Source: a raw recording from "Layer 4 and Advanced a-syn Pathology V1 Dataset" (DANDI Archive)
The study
Alpha-synuclein preformed fibrils, which seed Lewy-like aggregates, were injected into mouse primary visual cortex (V1), and neuronal calcium was imaged there in living mice, in layer 4 at 3-6 months after injection and in another line at a later stage.

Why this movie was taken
It is one of many recordings collected to follow V1 activity after injection, and was not chosen for what it shows. It is a spontaneous run (session 4mpi-spont03) from Scnn1a-Cre:GCaMP8s mouse 1269, 4 months after injection; the file does not say whether this mouse got fibrils or was a control. Two-photon imaging of GCaMP8s, targeted mainly to layer 4 excitatory neurons, brighter when they fire; aggregates are not labelled. Left: fluorescence, fixed contrast. Right: same field, dF/F against each pixel's 30th percentile in this clip, black 0% to white +56%; fine speckle is noise, embossed edges are tissue motion. Clip 0-59.6 s, 150 frames, 0.4 s apart, each averaging 4 raw frames (10 Hz), from raw frames 1595-2194 of 3000; brief events are blurred. Rigidly aligned, smoothed; bleaching uncorrected. Scale not recorded; view may be rotated or mirrored.

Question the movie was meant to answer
Without a stated visual stimulus, which cells or regions change in fluorescence, when, how often, and are the changes isolated or shared across the field?

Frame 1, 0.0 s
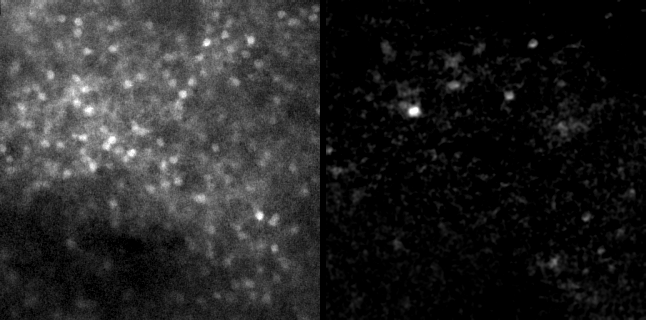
Layer 4 excitatory neurons of mouse V1 are sitting in a sparse, mostly quiet state, with one cell clearly active. These neurons are the main cortical target of visual thalamic axons, and they also excite one another and pass signals to layer 2/3, while local inhibitory cells, not targeted here, limit their firing. When a neuron spikes, calcium enters through voltage-gated channels and binds GCaMP8s, so its soma brightens within tens of milliseconds and dims over some hundreds as calcium is cleared. Without a stated stimulus, changes should reflect ongoing thalamic and recurrent drive and the animal's arousal. In other work, alpha-synuclein aggregates disturb synapses and excitability, but this mouse may be a control, so no activity here can be assigned to pathology.

Many small round somata stand out over a hazy background, probably neuropil and out-of-focus cells; resting brightness mixes expression with activity. The poorly lit zone on one side is probably shadowed by a surface vessel, so silence there is hard to judge. In dF/F, one soma within the densest cluster is strongly elevated, and a few scattered cells are modestly so. Faint, wider patches may be neuropil activity. Nothing indicates a field-wide event, though one frame cannot show whether these cells are rising or decaying.

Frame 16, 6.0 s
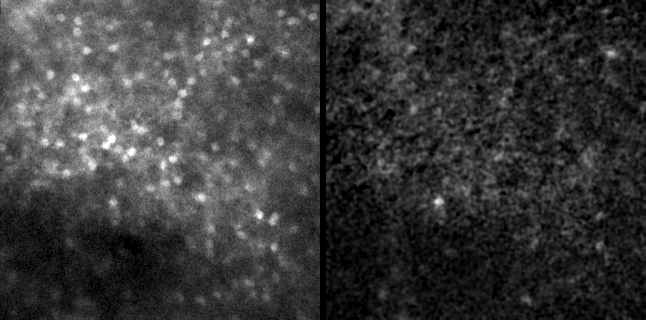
Single layer 4 neurons take turns firing, while a weaker, shared change comes and goes across the field. The strongly active cell of the dense cluster fades slowly: its GCaMP8s signal drops from over 50% to about 30% by 0.8 s, then tails off over several seconds. That outlasts an isolated transient, so it probably kept firing weakly. A second cluster neuron switches on abruptly at 1.6 s and has nearly returned to baseline by 3.2 s; a different cell, bordering the shaded zone, is bright at 6.0 s.

On the opposite, sparser side, a blurred patch wider than a soma strengthens from 1.2 s, peaks at 2.4-2.8 s with several nearby somata, then fades by 4.0 s. This is probably local neuropil or out-of-focus cells sharing input.

The wider tissue rises by about 7% at 2.8-3.2 s, falls below baseline at 4.8-5.2 s, then climbs to about 12% by 6.0 s, in the shaded zone about as much as elsewhere. Resting somata stay equally sharp, so shared thalamic or arousal-related drive to neuropil is more likely than tissue motion, though an overall brightness change is not excluded.

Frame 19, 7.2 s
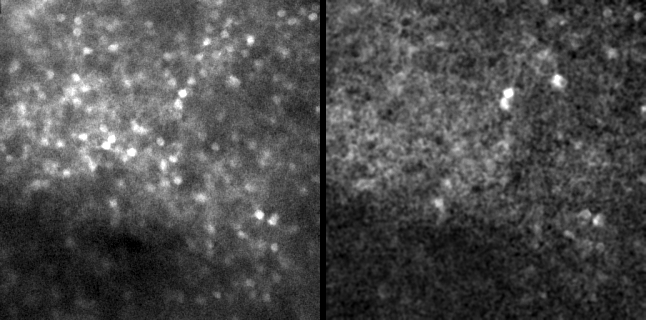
Layer 4 activity shifts from isolated cells to a small, loosely synchronous group, accompanied by a broad rise in the surrounding tissue. Two touching somata between the dense cluster and the sparser side begin to brighten at 6.8 s and are strongly active by 7.2 s, when another neuron on the sparser side joins them. A cell beyond the shaded zone's far edge is also up from 6.8 s. Near-coincident onsets suggest common thalamic or recurrent input, though 0.4 s sampling cannot order the spikes. The cell bordering the shaded zone dims but stays elevated, so it probably kept firing weakly.

At 7.2 s the haze reaches about 20% above baseline, most in the dense cluster, more than at 3.2 or 6.0 s. The shaded zone rises by nearly the same fraction, about 18%, although its low light mutes the displayed change, so the rise is shared by the whole field. It lacks embossed edges and resting somata keep their sharpness, which favours neuropil calcium over sideways motion or defocus, perhaps an arousal-linked or network up-swing; an overall brightness change could add to it.

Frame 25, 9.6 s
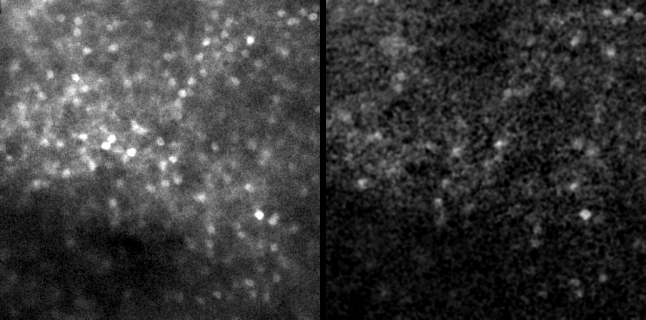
The layer 4 network partly relaxes from its shared rise and returns to scattered firing, without settling to baseline. The haze eases from about 20% at 7.2 s to 12% by 8.0 s, then holds at roughly 11-16% through 9.6 s, so the shared drive probably continues at a lower level. The touching pair and their partner on the sparser side fade unequally: one of the pair is back near the haze level by 9.2 s, while the other and the partner are still raised at 9.6 s. That outlasts a typical GCaMP8s decay after a few spikes, so their firing probably tapered off rather than stopping abruptly.

Beyond the shaded zone, the cell active at 7.2 s quiets, while its immediate neighbour starts to brighten at 8.4 s and stays strong from 8.8 to 9.6 s, consistent with repeated spiking. Adjacent cells are thus not locked together. A patch wider than a soma, above the dense cluster, persists from 8.4 s, probably local neuropil or out-of-focus cells. Several cluster neurons also rise modestly and unevenly, and the cell bordering the shaded zone is up again from 8.4 s.

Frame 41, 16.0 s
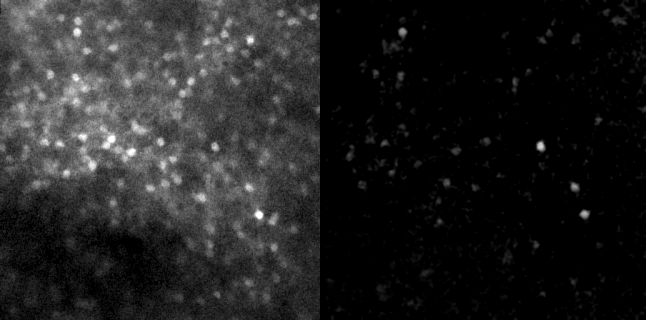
Layer 4 firing now includes a sustained ensemble rather than only brief, turn-taking transients. On the sparser side, the cell strongly active at 9.6 s stays lit throughout, easing slightly at 12.4 s and strengthening again from 13.2 s. Two neighbours join it: one has been moderately raised since about 9.6 s, the other starts at 11.6 s, and both jump at 13.2 s. All three are strong from 13.2 to 15.2 s and still elevated at 16.0 s. This outlasts a single GCaMP8s decay, so they probably spike repeatedly, perhaps sharing thalamic or recurrent input. By contrast, a dense-cluster cell and one near the shaded zone's far edge peak at about 11.6-12.0 s and have dropped by half or more by 12.8 s.

Above the dense cluster, the earlier broad patch flares at 12.8 s, then a distinct soma beside it lights up at 14.8 s while two neighbours stay modestly raised. This local group thus recurs, with changing membership.

The haze rises at 11.6 and 14.8 s but falls to or below baseline at 16.0 s while the trio stays lit. Somatic firing and the shared signal can therefore diverge; the haze may follow neuropil drive, though an overall brightness change remains possible.

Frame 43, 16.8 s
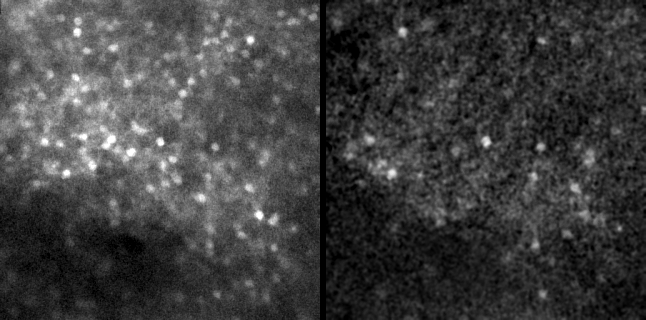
Layer 4 hands activity from one small ensemble to another while a field-wide rise builds. The sparser-side trio is past its peak: two of its cells keep declining to 16.8 s, as expected if their spiking slowed and calcium was cleared, while the third rises again with the haze and may have resumed firing. Meanwhile, a neuron between the dense cluster and the sparser side climbs from faint to strong, and a small group in the cluster, where it borders the shaded zone, brightens from 16.4 s. Another cluster cell peaks at 16.4 s and is already fading at 16.8 s, so these cells share a window but not a time course.

The surrounding haze goes from slightly below baseline to about 15% above it in 0.8 s, and the shaded zone rises by the same fraction. Because two of the trio fall as it rises, a uniform brightness change cannot explain everything, and resting somata stay as sharp as before, so defocus is unlikely. Shared synaptic drive to neuropil is plausible, probably arousal-related or recurrent; in layer 2/3 of mouse V1, neuropil fluctuations are coherent over at least 200 micrometres (PMC5519560).

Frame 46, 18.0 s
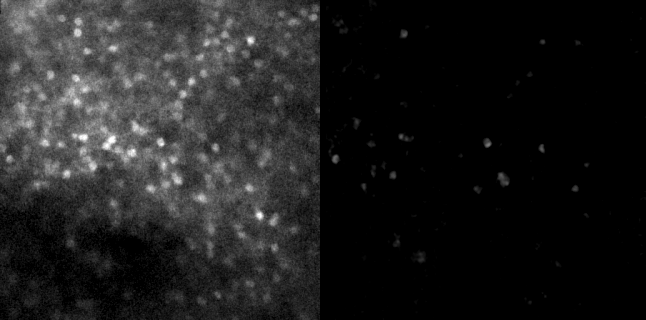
Layer 4 firing passes to new small groups as the shared rise ends. A touching pair between the dense cluster and the sparser side, a different pair from the one active at 7.2 s, flashes at 17.2-17.6 s and is only weakly raised at 18.0 s. The neuron near it that was strong at 16.8 s dims but remains elevated, while the cluster cells bordering the shaded zone fade by 17.2 s. One of the sparser-side trio peaks again at 17.2 s, and a cell at the cluster's outer margin lights up from 17.6 s, suggesting shifting recurrent or thalamic input rather than one common burst. Two spots inside the shaded zone also brighten from 17.6 s, so some activity is detectable there.

The haze persists at 17.2 s, weakens by 17.6 s, then drops below baseline nearly everywhere at 18.0 s, shaded zone included. Resting somata keep their sharpness and lose less contrast than the tissue around them loses light, so a fall in diffuse neuropil signal is likelier than refocusing, though an overall brightness change may add to it. The somata still lit against it are the firmer evidence of firing.

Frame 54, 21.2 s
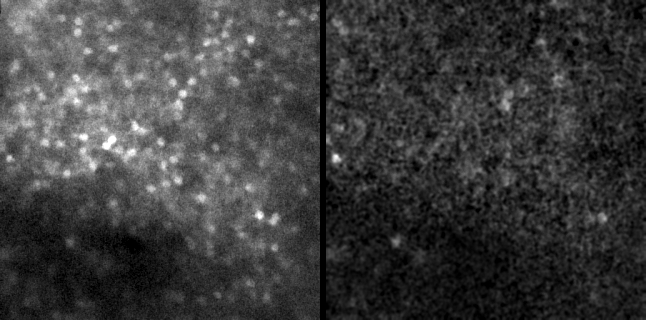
Layer 4 passes through an apparent lull, then a few cells fire while the shared signal returns unevenly. At 18.4-18.8 s nearly the whole field sits about 15% below baseline and the lit somata almost vanish. Some of this silence is only apparent: two or three somata are still 15-25% above their dark surroundings at 18.4 s, as expected while calcium clears. Resting somata stay equally sharp, so a low in diffuse neuropil signal, an overall brightness change, or both are likelier than a focus shift.

The haze is back at baseline by 19.2 s and slightly up by 19.6 s. At 20.0-20.4 s it favours the cluster and shaded zone over the lower sparser side, then spans the field at about 13% by 21.2 s. That unevenness argues against a purely uniform change; regional neuropil drive is possible.

Individual firing is clearer. A sparser-side neuron rises at 19.6 s, peaks at 20.0 s and is weaker by 21.2 s, while one between the cluster and the sparser side peaks at 20.4 s. The touching pair active at 7.2 s brightens again, unequally, and is up at 21.2 s. A cell at the cluster's outer margin is strong again, and one spot in the shaded zone recurs.

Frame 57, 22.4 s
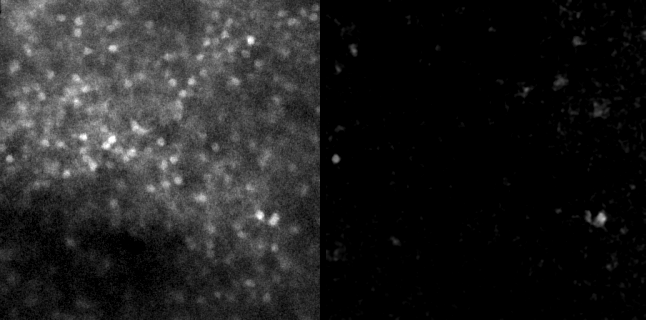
The layer 4 shared rise collapses again, while a few neurons keep firing through it. The haze weakens at 21.6 s, lingers unevenly at 22.0 s, then drops below baseline almost everywhere by 22.4 s, including the shaded zone. As at 18.0 s, resting somata keep their sharpness, so neuropil quieting, perhaps with an overall brightness change, is likelier than a focus shift; either way, the darkness of other cells is not proof of silence.

The cells that stand out are firmer evidence. The neuron at the dense cluster's outer margin stays lit throughout, suggesting continued spiking. On the sparser side, one of two neighbouring somata strengthens to its brightest at 22.4 s, against the falling background; the crescent beside it could be its partner or a motion edge. The pair above the cluster's inner end fades by 22.0 s as a neuron farther out peaks at 21.6 s and declines. A wider patch near that neuron appears from 22.0 s, probably local neuropil or out-of-focus cells. The shaded-zone spot wanes.

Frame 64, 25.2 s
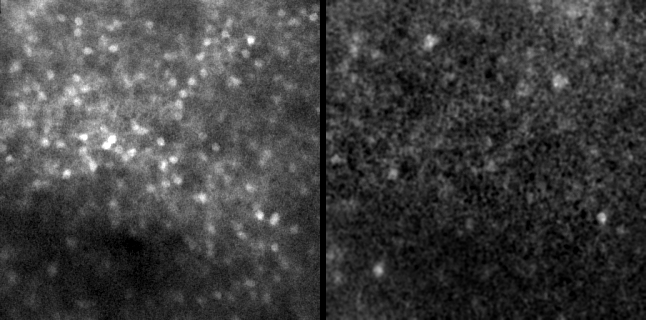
Layer 4 firing moves to several widely separated neurons, while the shared signal returns first in patches and then across the field. The cell at the dense cluster's outer margin flickers, dim at 22.8 s, up at 23.2-23.6 s, off by 24.0 s and up again from 24.8 s, so it probably fires in short bouts. The sparser-side neuron fades to about half by 24.8 s, then brightens at 25.2 s, suggesting renewed firing. A neuron above the outer part of the cluster is strong at 23.6-24.0 s and wanes, as does one between the cluster and the sparser side. At 24.8-25.2 s, a shaded-zone cell and another above the cluster light up, far apart, so shared timing need not mean local coupling.

The haze favours the tissue above the sparser side at 22.8-23.2 s, ebbs, then favours the tissue above the cluster at 24.8 s while the lower sparser side stays near baseline. Regional neuropil drive could do this, as could focal tilt. By 25.2 s it spans the field at about 15%, shaded zone included, so an overall brightness change remains plausible alongside shared drive.

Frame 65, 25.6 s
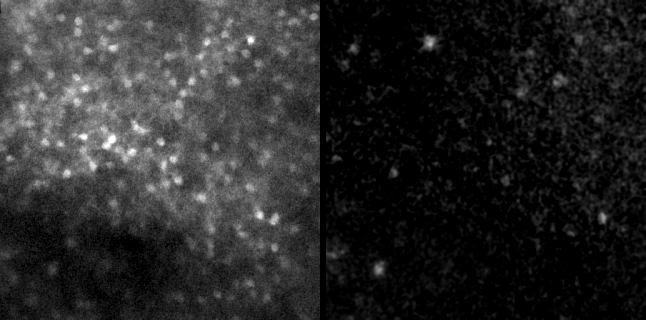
Layer 4 loses its shared rise within 0.4 s, while several separated neurons hold their calcium signal. The cell above the dense cluster stays strong against the darkened tissue, and the shaded-zone cell remains lit, so both probably kept spiking or had fired too recently for calcium to clear. The neuron near the outer edge above the cluster that was strong at 24.0 s again stands out as a distinct soma. The sparser-side neuron that had just reactivated weakens, as does a broader bright spot higher on that side, while a cell at the cluster's border with the shaded zone persists faintly.

The haze falls to about baseline over the cluster and shaded zone but stays slightly raised over the upper sparser side. That unevenness argues against a purely uniform brightness change. Regional neuropil drive could outlast the rest there, but a focal tilt could look similar. Resting somata show no change in sharpness across the drop, so general refocusing is not supported.

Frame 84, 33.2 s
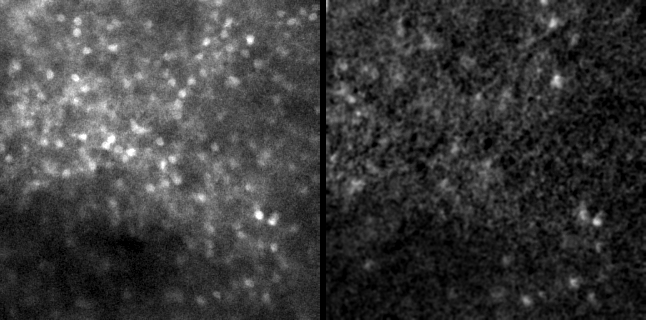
Layer 4 firing rotates through separated neurons, some active for seconds, and ends in a broader rise. The cell above the dense cluster wanes by 28.0 s, but a modest patch recurs there from 30.8 s. The shaded-zone cell stays lit through 26.8 s and has faded by 29.6 s, while an upper sparser-side neuron, lit at 26.8-28.0 s, is quiet by then.

Beyond the shaded zone, one neuron turns on by 28.0 s, weakens at 29.6 s as a nearby cell flares, then is strong at 30.8-32.0 s, suggesting renewed spiking. A cell at the cluster's outer side follows a similar course, peaking at 30.8 s, despite the distance.

The haze favours the upper sparser side at 28.0 s but the cluster side at 29.6 s, so the shared signal is not one uniform drive; regional neuropil activity or focal tilt could explain this. At 33.2 s it rises widely as two neighbouring sparser-side neurons brighten together, probably from common input, though tissue displacement and dark-edged somata show motion contributes.

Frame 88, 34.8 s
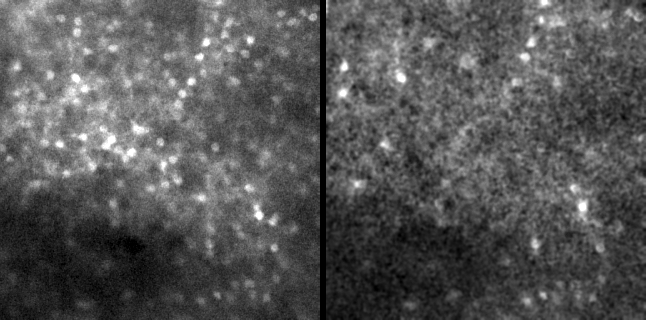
Layer 4 moves from scattered firing into a broader shared up-swing that recruits cells in several places. The two sparser-side neurons part company: one fades after 33.2 s, while its neighbour is building again by 34.0 s and is strong at 34.4-34.8 s, so their pairing was brief. Between the cluster and the sparser side, a small group peaks around 33.6-34.0 s and has faded by 34.8 s.

Above the dense cluster, three separated neurons strengthen together from about 33.6-34.0 s and stay strong, one of them already active since 29.6 s, and another near the cluster joins from 34.4 s. This suggests shared thalamic or recurrent drive followed by continued spiking. At 34.8 s several somata in a line on the upper sparser side brighten within 0.4 s, probably sharing input.

The haze climbs over about 1.6 s to about 25%, the highest of the clip so far. The shaded zone rises in proportion, reaching about 22% at 34.4 s despite its muted display. Image sharpness does not change, so the gradual build alongside somatic recruitment favours neuropil activity, perhaps arousal-linked, over a focus shift.

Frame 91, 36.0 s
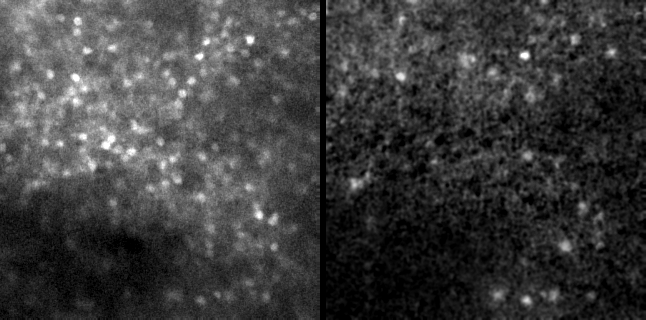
Layer 4's shared up-swing subsides, and firing narrows to a few persistent cells while the group beyond the shaded zone becomes active again. Of the line of upper sparser-side somata, all but one have dimmed by 35.2 s, while that one stays strong through 36.0 s, suggesting continued spiking. The others' brief rise fits a few spikes. Above the dense cluster, one cell holds until 35.6 s and then weakens, while its two outer companions fade sooner. The strong lower sparser-side neuron also declines from 35.2 s, as expected when spiking slows and calcium is cleared.

Beyond the shaded zone, the neuron that was strong at 32.0 s strengthens again from 35.2 s and neighbours join at 35.6-36.0 s, while another sparser-side cell turns on at 35.6 s. This staggered recruitment suggests local recurrent or shared input.

The haze falls over about 1.2 s from 25% to 13%, unevenly: about 16% remains above the cluster, 9% within it and 5% in the shaded zone. That graded, regional fall fits neuropil quieting. The dark specks around the cluster are motion edges rather than silenced tissue.

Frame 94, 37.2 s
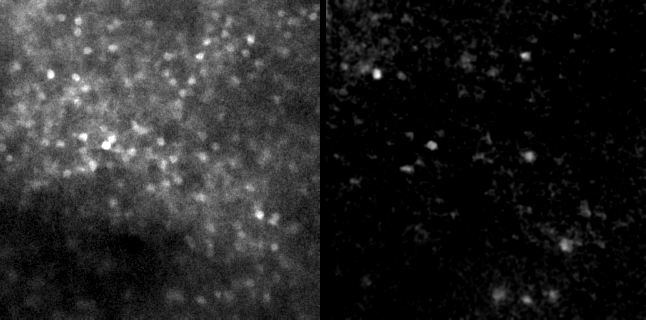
Layer 4 recruits new neurons one after another, and several keep their calcium signal as the shared rise collapses. Above the dense cluster, a quiet neuron becomes the brightest in the field within 0.4 s, at 36.4 s, and remains strong at 37.2 s, as a burst followed by continued or slowing spiking would produce. A patch beside it rises with it but fades sooner, while the nearby cell lit at 36.0 s wanes, so these neighbours do not share one time course. By 36.8 s two cluster cells join, one at the shaded-zone border, and a mid-sparser-side neuron strengthens, probably through shared or recurrent input.

The group beyond the shaded zone and the lower sparser-side cell stay raised for over a second, favouring repeated spiking.

Between 36.8 and 37.2 s the haze drops from about 14% to baseline, shaded zone included, staying slightly higher in the tissue above the cluster and beyond the shaded zone. Resting somata keep their sharpness and most of their contrast, so a loss of diffuse neuropil signal, perhaps with an overall brightness change, explains this better than a focus shift.

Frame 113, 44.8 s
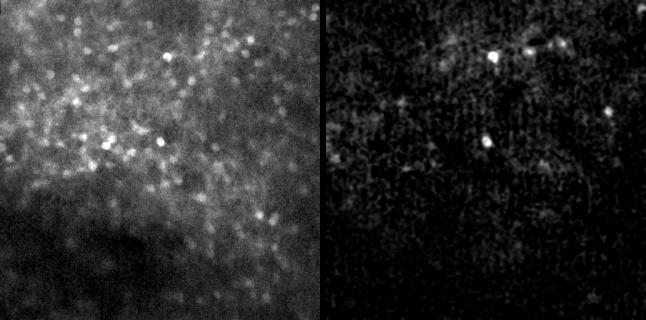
Layer 4 firing becomes sparser and passes to a few separated cells, some of which fire in two bouts. The strong neuron above the dense cluster dims by 38.0 s, brightens again at 38.8 s and then wanes, and the group beyond the shaded zone fades by 42.4 s with its lower sparser-side companion, as expected when spiking ends. A neuron between the cluster and the sparser side is strong at 39.6-41.6 s, near baseline by 43.6 s and strong again at 44.8 s. A cluster cell at the shaded-zone border instead stays lit from 39.6 to 43.6 s, too long for one GCaMP8s transient, so it probably spiked repeatedly.

A neuron at the far upper edge of the sparser side flashes at 42.4-43.2 s. An upper neuron, faint at 42.4-43.6 s, surges by 44.8 s, as does an outer sparser-side cell. Shared input is possible; dark edges beside two other upper spots suggest motion there.

The haze rises modestly at 38.4-39.2 and 42.4-42.8 s, dips at 42.0 s, falls to about 15% below baseline at 44.0 s, then returns, weakest in the shaded zone. Some somata stay lit through that low, so the silence is partly apparent, reflecting lost diffuse signal or an overall brightness change.

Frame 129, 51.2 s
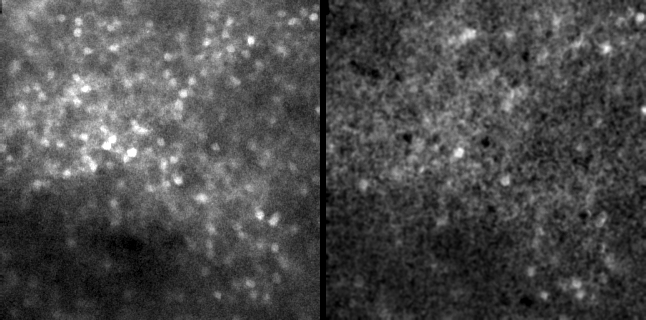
Layer 4 firing winds down from two strong neurons to near silence, then a broad rise returns with a new set of active cells. The upper neuron and the one between the cluster and the sparser side stay bright through 46.8 s and drop at 47.2 s, so their spiking probably lasted about two seconds. As they end, a cluster cell at the shaded-zone border and another toward the sparser side light up at 46.8 s, both nearly gone by 48.0 s. A shaded-zone cell appears at 46.4 s and holds for over three seconds, still raised at 50.0 s, so it probably spikes repeatedly.

The haze dips below baseline at 45.6 s and again at 47.6-48.0 s, lifts field-wide to about 15% at 49.2 s, eases at 50.0 s and reaches about 20% at 51.2 s. By then a cluster neuron, an elongated streak above the cluster and a group on the lower sparser side are lit, perhaps sharing input. A few somata, including the one between the cluster and the sparser side, stay at resting level and look dark against the brightened haze. Most resting somata rise with their surroundings and stay sharp, so neuropil drive with these cells silent is likelier than a focus shift, though an overall brightness change may contribute.

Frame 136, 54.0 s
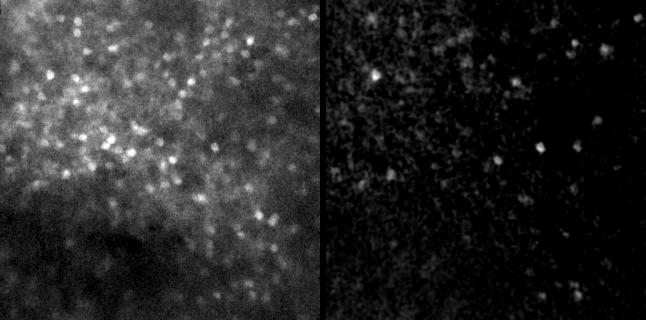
Layer 4 holds its shared rise for about two seconds, then a new, widely spaced set of neurons fires as it collapses. The haze recedes first on the lower sparser side, from about 52.0 s, grows to about 22% above the dense cluster at 53.2 s, and drops almost everywhere by 54.0 s. Regional neuropil drive could outlast the rest there. Resting somata keep their sharpness through the fall, which gives little support to refocusing.

The lower sparser-side group and the lit cluster neuron fade by 52.8-53.2 s, as expected once spiking slows. The streak above the cluster stays lit from 51.2 s to about 53.2 s; it could be a process or a row of out-of-focus cells. Meanwhile, upper sparser-side neurons join one already active and stay raised for over a second, and a cell at the shaded-zone border peaks at about 52.8 s, favouring repeated spiking.

Around 53.6 s, neurons above the cluster, between it and the sparser side, and on the sparser side itself brighten nearly together. The one above the cluster is the neuron that was brightest at 36.4 s. It and a sparser-side cell remain strong at 54.0 s while others wane. Rising against falling haze, they are good evidence of firing, perhaps from shared thalamic or recurrent input.

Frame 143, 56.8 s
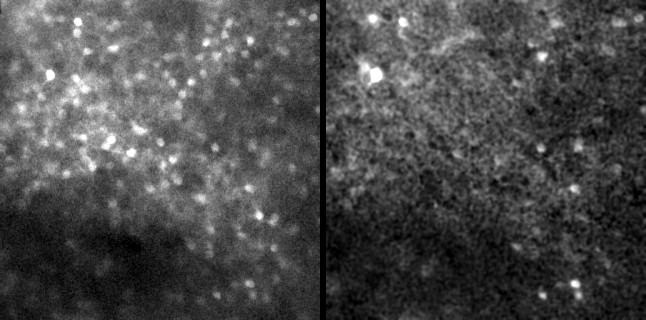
Layer 4 passes through an apparent field-wide silence, then one neuron above the dense cluster fires persistently while a new shared rise builds. At 54.4 s nearly every signal falls at once, including recently lit somata, and partly returns by 54.8 s. The haze is then about 10% below baseline, yet several of those somata stay above their surroundings, so this is a brief loss of diffuse signal or overall brightness more than network silence.

The neuron above the cluster, already lit at 53.6-54.0 s and strong earlier at 36.4 s, surges by 54.8 s and stays near the display maximum through 56.8 s, so it probably spikes repeatedly. Its immediate neighbour strengthens only by 56.0-56.4 s, showing partial coupling or shared input. A cell farther out is also sustained, and another joins at 56.8 s. Beyond the shaded zone, a small group stays raised from 54.8 s. A sparser-side neuron dims, brightens again at 56.0 s, then wanes.

The haze builds over about 0.8 s, most above the cluster (about 24%) and least on the lower sparser side (about 12%), with the shaded zone between (about 15%). That graded, regional spread favours neuropil drive, although axial motion remains possible.

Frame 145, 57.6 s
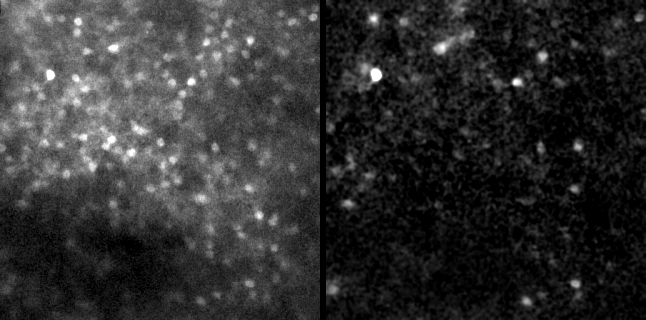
Layer 4's shared rise collapses within 0.8 s, while the dominant neuron keeps firing and a few others join. The haze recedes first from the cluster, lingers above it at about 23% at 57.2 s, and is near baseline over much of the field by 57.6 s, though still slightly raised above the cluster. It thus fades last where it was strongest, which fits regional neuropil drive; resting somata show no change in sharpness that would point to focus.

The neuron above the cluster stays near the display maximum, now for almost 3 s, so it probably continues spiking; its neighbour and one outer cell weaken. Farther out, the streak that was already lit around 50-53 s gains a bright soma at its near end by 57.2 s. Because the streak was lit without this soma, it is more likely separate cells or processes than that cell's dendrite.

An upper sparser-side neuron, raised since 56.0 s, stands out strongly by 57.6 s. Beyond the shaded zone, the earlier pair wanes as another cell appears at 57.2 s, as do cells at the shaded zone's border and inside it.

